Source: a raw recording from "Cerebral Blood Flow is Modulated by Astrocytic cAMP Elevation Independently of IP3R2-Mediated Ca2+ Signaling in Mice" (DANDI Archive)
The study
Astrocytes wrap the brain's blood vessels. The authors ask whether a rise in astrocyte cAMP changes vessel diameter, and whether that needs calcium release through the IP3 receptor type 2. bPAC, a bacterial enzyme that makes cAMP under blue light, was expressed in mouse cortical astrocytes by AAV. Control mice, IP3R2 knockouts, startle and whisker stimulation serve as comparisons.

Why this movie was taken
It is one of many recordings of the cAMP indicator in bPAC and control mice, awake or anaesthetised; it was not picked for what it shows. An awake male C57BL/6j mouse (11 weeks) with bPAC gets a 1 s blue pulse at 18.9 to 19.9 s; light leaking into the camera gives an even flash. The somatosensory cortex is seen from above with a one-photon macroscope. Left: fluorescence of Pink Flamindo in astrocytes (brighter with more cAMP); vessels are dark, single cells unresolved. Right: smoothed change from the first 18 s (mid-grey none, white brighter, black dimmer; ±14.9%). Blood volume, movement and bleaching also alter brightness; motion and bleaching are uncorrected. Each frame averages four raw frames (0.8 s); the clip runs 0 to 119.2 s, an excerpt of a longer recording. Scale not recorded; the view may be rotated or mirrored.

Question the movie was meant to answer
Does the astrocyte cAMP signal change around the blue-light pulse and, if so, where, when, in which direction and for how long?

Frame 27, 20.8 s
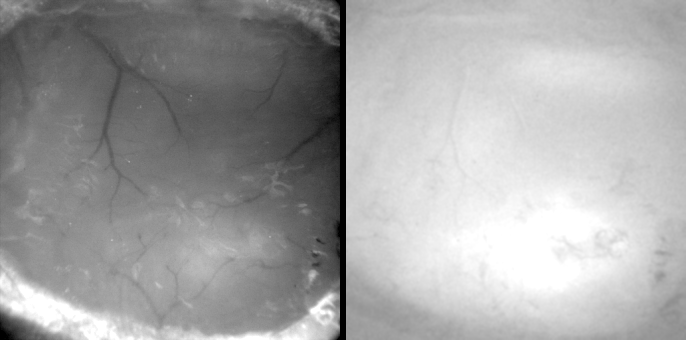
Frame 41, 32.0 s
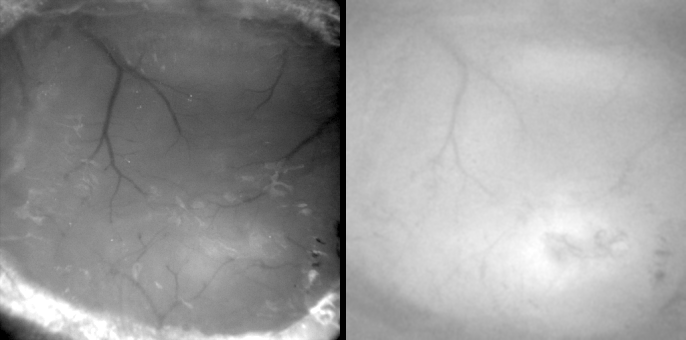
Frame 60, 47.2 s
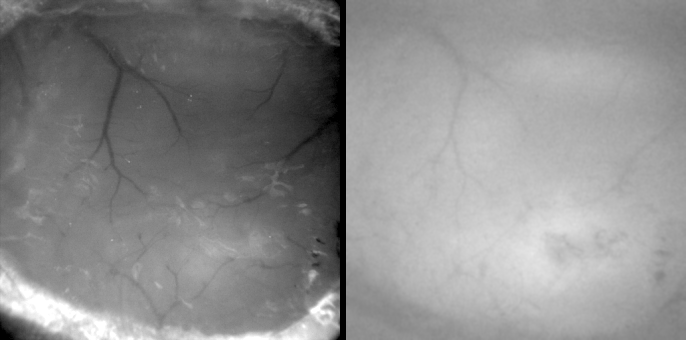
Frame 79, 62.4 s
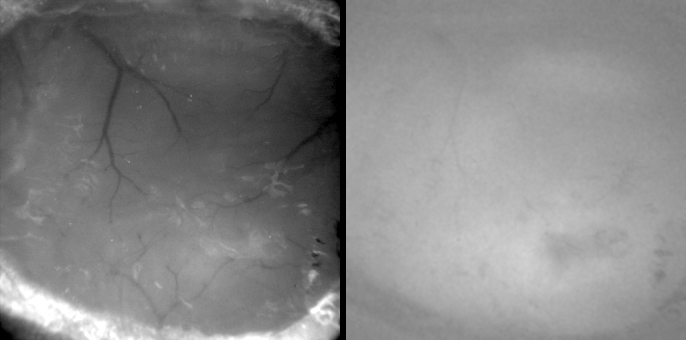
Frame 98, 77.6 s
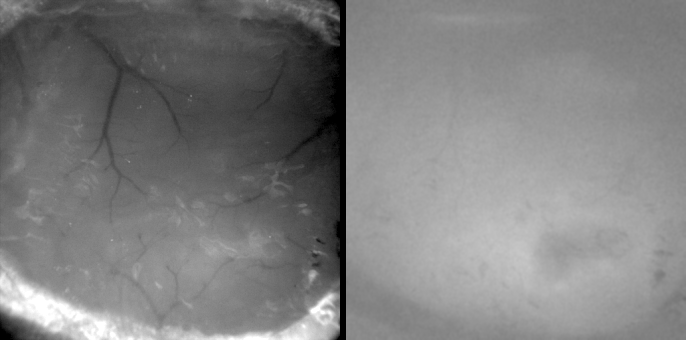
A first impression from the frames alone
A sharply bounded patch loses its cAMP signal earlier than the surrounding focus. At 20.8 s only strand-like structures inside the focus respond less. By about 64-72 s the whole patch is a filled darker area with a crisp edge on one side and a slanted lower border, while tissue just outside stays raised. According to the notes, its response falls from about 95% to 55-70% of its neighbours', then the gap roughly halves as they come down. Dilution by fixed, cAMP-insensitive fluorescence would give a constant fraction, so it cannot explain the drift. Inference: bright tissue at rest may mean dense AAV expression, where high cAMP could activate PKA and phosphodiesterase 4 and speed clearance, or where bPAC output or ATP supply is shorter-lived. Extra bleaching or blue-light damage to bright sensor is the main rival, because a small deficit remains at the end.

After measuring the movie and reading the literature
One brain patch loses its cAMP signal early
After a light flash raises the messenger cAMP in mouse brain astrocytes, one sharply edged patch dims earlier than its surroundings, in both awake trials of one mouse and at the rim of a patch in one of two other mice; why it does so, and whether its edge truly moves, is not settled.

The tests that would decide the cause could not be run: a cAMP-insensitive sensor, enzyme inhibitors, histology, or a second wavelength for blood. Two tests run last went against my first reading and have narrowed it.

What is seen. A one-second blue flash makes bPAC raise cAMP in astrocytes, and the signal falls over about 100 s. In the main movie a patch is 2% below the tissue on its left soon after the flash, 4% below at 54-58 s and 1.7% below at the end, well outside what random pairs of spots show. Tissue at its left side begins brighter than its neighbour and ends dimmer. Fixed fluorescence, with or without a linear drift, cannot produce this; it explains only the early strand-shaped deficit.

How often. The growing and shrinking gap occurs in 3 of 5 bPAC movies, from 2 of 3 mice. The same mouse's two awake trials match closely in place and time. In the second mouse, the rim of a patch equals its surroundings at 23 s and falls almost 4% below; I placed that region after seeing it. The anaesthetised 3 s trial shows a fixed deficit with no growth by 68 s, and the third mouse has no compact patch. The single control shows neither patch nor cAMP response.

Does the edge move? Its half-level position shifts by about 25 px, and half-drop times increase outward on all ten rays in the two awake trials. The second mouse does not show this order, 0 of 3 rays. Two fixed maps with different time courses reproduce nearly all the shift, leaving only a small, repeatable remainder. I therefore do not claim a moving front.

What could cause it. Earlier ending of cAMP in the patch is my best reading, at about 60%: through a lower peak hidden by sensor saturation, faster breakdown, or altered astrocytes near an injection. None is tested. The feedback idea gains from the local link with resting brightness, but across whole windows stronger responses last longer in all five bPAC movies. Blood volume is a serious rival: vessel contrast in the patch rises relative to outside in both awake trials. Lasting bleaching is unlikely, since resting light fell equally inside and outside between those trials. Averaging, clipping and drift do not explain a gap that grows over 30 s in the unclipped panel.

The source paper could not be opened. The nearest paper opened uses the same sensor and enzyme in cultured cells and shows that duration depends on light dose. Patchwise early ending in living cortex is what remains as new.

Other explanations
1. Blood volume in the patch absorbing light: about 25% as the main cause or a large part. FOR: vessel contrast in the patch minus outside rises from -0.025 (36 s) to +0.018 (60 s) to +0.08 (96 s) in main and from -0.037 to +0.012 to +0.042 in rec_16130224 (pre-light sd 0.007). This went against my first reading. AGAINST: the vessels keep darkening after the gap has begun to shrink in main; sharp non-vascular outline. Not excludable at one wavelength.
2. PKA/PDE4 feedback where expression is dense (included above, 15%). FOR: rest brightness tracks the local deficit; the swept strip responds strongly first. AGAINST: across the window stronger responses end LATER in all 5 bPAC movies (rho 0.51-0.85); local correlations are weak (0.06-0.39).
3. Bleaching or light damage: 5%. AGAINST: resting light fell alike between the two awake trials (core 0.940, left 0.943) although the core ends 1.7% lower in the main clip. Trial order and spacing assumed from file numbers; a small broad residual focus remains.
4. Mixture of depths, or fixed fluorescence plus a separate layer: 10%. Two fixed maps explain most of the spatial change, so layers with different decay are possible; simple dilution is not enough.
5. Data handling: averaging to 0.8 s and smoothing cannot make a gap that grows over 30 s. Clipping affects early right-panel frames (98% of the swept strip), so the unclipped left panel was used. Baseline slopes differ by 0.3-0.6 %/min, too small for 2%. The clip ends before full recovery is seen.
6. True spreading shut-off front: 5%.

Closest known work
Nearest opened: PMC5544736: Pink Flamindo with bPAC in HeLa cells; peak and duration depend on pulse length; Kd 7.2 uM; imaged in cortical astrocytes in vivo with forskolin/IBMX. Same sensor and enzyme. Left as new: patchwise early ending in living cortex.
PMC6981284 (opened): Pink Flamindo in cortical astrocytes in vivo under noradrenaline release; no bPAC, and no patchwise decay in the passages read.
PMC8522238 (opened): bPAC in neurons, photocurrent half-decay 10 s; no tissue map.
PMC12554215 (opened; search words not found, so not informative): red-light cyclase in cortical astrocytes.
PMC4346272 (not opened; abstract): PKA activates long PDE4 forms, the basis of rival 2.
Only passages around search words were read.

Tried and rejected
Withdrawn after checking: a border that creeps outward. Rank-2 reconstruction reproduces most of it, and the second mouse shows no outward time order (0 of 3 rays). Withdrawn: 'vessels did not darken as the gap peaked'; patch-minus-outside contrast does rise. Threshold area does not grow. Steepest-fall time maps are dominated by shared steps near 70-78 s. Logistic fits hit bounds. Registering the anaesthetised session did not improve overlap. No distances in micrometres, since scale is not recorded.

